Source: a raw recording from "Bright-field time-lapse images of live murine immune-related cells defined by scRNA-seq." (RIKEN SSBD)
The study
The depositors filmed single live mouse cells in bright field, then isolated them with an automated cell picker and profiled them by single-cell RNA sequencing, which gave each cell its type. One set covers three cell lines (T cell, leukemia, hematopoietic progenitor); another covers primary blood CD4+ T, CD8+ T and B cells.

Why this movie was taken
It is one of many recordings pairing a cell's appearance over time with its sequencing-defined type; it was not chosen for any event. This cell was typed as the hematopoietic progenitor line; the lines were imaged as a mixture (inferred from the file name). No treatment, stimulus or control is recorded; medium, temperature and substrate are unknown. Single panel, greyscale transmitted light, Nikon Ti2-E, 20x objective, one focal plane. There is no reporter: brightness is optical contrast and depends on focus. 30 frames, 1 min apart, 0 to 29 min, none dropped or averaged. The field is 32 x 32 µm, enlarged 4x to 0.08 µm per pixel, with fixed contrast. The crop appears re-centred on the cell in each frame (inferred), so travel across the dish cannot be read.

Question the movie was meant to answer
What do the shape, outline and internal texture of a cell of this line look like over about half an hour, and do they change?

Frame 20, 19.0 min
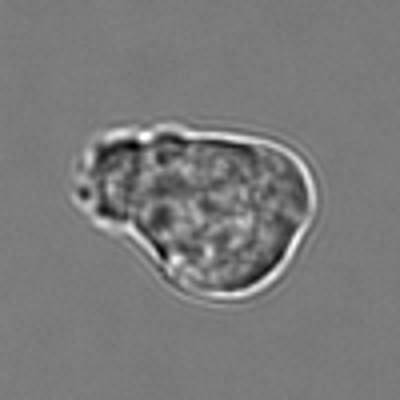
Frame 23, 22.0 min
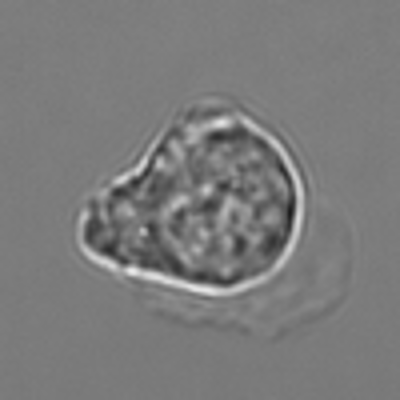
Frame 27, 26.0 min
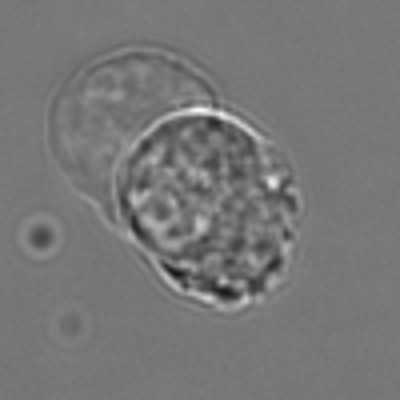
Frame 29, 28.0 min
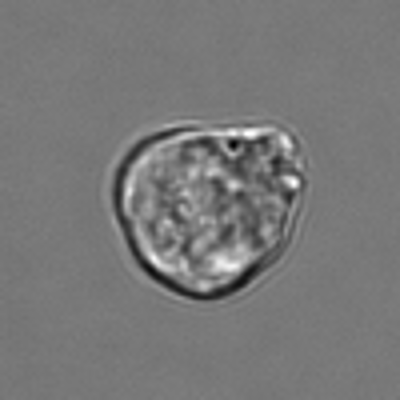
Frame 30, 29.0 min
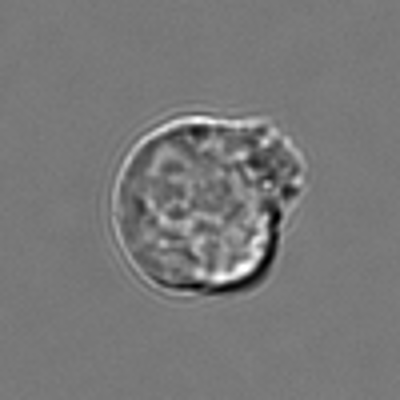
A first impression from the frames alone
Identity is swapped or ambiguous during contact, so the image-to-transcriptome pairing may belong to either cell. Seen: a faint arc appears outside the cell at 21 min, two full outlines overlap at 25 min, the cell farther from the newcomer's side is a ghost by 26-27 min, and one cell remains at 28-29 min. Position in the pair suggests the survivor is the newcomer. Shape points the other way. At 25 min the original is the longer cell (about 17 µm) with a rough end and the newcomer is smooth and round (about 14 µm). At 26 min the fading cell looks smooth and round (about 14 µm) and the sharp one is longer with a rough end. The broad dark rim used to identify the newcomer is present at 25, 27 and 28 min but weak at 26 min, so it depends on focus. Inference: either the crop changed cells, or the cells slid over each other and exchanged sides. Either way, a type label for this track may not apply to all frames, and a touching pair could also be picked together.

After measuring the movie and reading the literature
The "second cell" is probably a double exposure
The cell that seems to meet another cell and be replaced by it is most likely one moving cell, photographed at two moments and blended where two neighbouring camera fields overlap, although one cell cannot be proved from this crop alone.

What could not be settled comes first. Whether the two outlines are one cell cannot be read from the pixels: their internal textures match at 0.39-0.56, but a known single cell matches itself only at 0.51 a minute later, so the comparison is blind. The unstitched fields and tile times are missing.

The first reader saw a progenitor cell joined by a second, crossing outlines, and a survivor of unclear identity. That sequence is there, once in six movies. An encounter is probably not its cause.

The strongest evidence is in the empty medium. A cell crawling up to another should not change camera noise elsewhere. In fixed corner patches noise averages 1.07 (76 patches, none below 0.96), drops to 0.89 at 20 min, before the first ghost arc, reaches 0.66 at 23-24 min and recovers by 28 min (also). Averaging independent exposures does this: an equal blend of two frames of this movie gave 0.695, or 0.63 with a half-pixel shift. At 20 min the right side is quieter than the left.

The outlines agree. The upper-left rim falls from 81 to 5 units over 21-27 min with its width near 0.6-0.7 µm, while the lower-right rim rises from 24 to 75 between 25 and 26 min. A particle also appears twice at 26 min, and its weights predict a noise ratio of 0.80 against 0.83 observed. The outlines are not copies from adjacent frames.

Processing could therefore have produced the whole finding: overlapping fields, taken at different moments and cross-faded, then cropped. Stitching is inferred; the record is silent. If field 2 is taken after field 1, the shape puzzle becomes one cell rounding up and repolarising between 25 and 26 min.

Against this: texture-based weights misfit the noise at 22, 25 and 26 min and do not sum to one; one corner at 23 min is quieter (0.55) than the blend control; and cell and particle are displaced in different directions, which requires motion between exposures.

Two of five other movies show a noise dip without a distinct second outline; three show none. Ghosts of moving objects at stitching seams are known (PMC4732040), and overlap blending is standard (PMC5504007). Nothing biological is left as new.

For this file, there is no strong reason to doubt the type label or suspect a picked pair, though neither was tested. Frames at 20-27 min should be left out of shape, texture and contrast measurements.

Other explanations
1. Blending is real, but the fields show different cells (large misregistration, or cells moving between exposures), about 10%. For: texture matching cannot exclude it. Against (inference): two cells staying in both fields would each appear in full contrast or doubled; it needs one cell per field for six frames.

2. Two real cells in contact with no blending, crop changing cells, about 4%. For: complete outlines; broad dark rim on B at 25, 27, 28 min. Against: contact does not lower noise in the corners, starting before the ghost, nor make both cells faint with sharp rims.

3. Averaging or interpolation of consecutive frames by depositors or exporter, about 2%. Against: patches match other frames at 0.37-0.61, as unrelated texture does, whereas a synthetic average gives 1.0; the A26 patch gave 0.62-0.79 everywhere because it includes strong edges, so is uninformative. The record says no averaging.

4. Defocus of a cell rising or sinking, about 1%. Against: rim width constant while rim peak falls 15-fold; noise dip.

5. Division or fusion, below 1%. Against: transparent overlap of two fading outlines.

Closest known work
Nearest opened: PMC4732040 (passages), ghosting in stitched video "caused by persons moving across seams". Same: a moving object doubled where stitched views meet. Differs: surveillance video, no noise test.

PMC5504007, MIST (passages opened): time-lapse microscopy mosaics with linear or non-linear blending in overlaps. Same: cross-fade of adjacent microscope fields. Differs: the passages read do not describe doubled moving cells.

PMC11512480, vEMstitch (not opened, abstract): ghosting from failed matching in electron microscopy.

PMC11081631 (passages opened): ALPS imaging and picking, 20x Nikon; nothing on stitching in passages read. That ALPS made this dataset is inferred.

What is left as new: nothing biological; only a data-quality note for this file, with a background-noise check that can flag it.

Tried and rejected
Texture matching for identity: uninformative, see above. Ellipse fits for size: occluded outlines fit poorly. Interior texture as exact predictor of noise: fails at 22, 25, 26 min. Pure registration offset: rejected, the particle moves up-left and the cell down-right in the same frame, if the particle is one doubled object. Double contours in the two other noise-dip movies: not convincingly seen. Background mean shift from about 123.5 to 120: compatible with a change of field, not diagnostic. The synthetic blends with a half-pixel shift are not fully realistic, because the shift alone lowers the noise of one frame from 1.05 to 0.83.

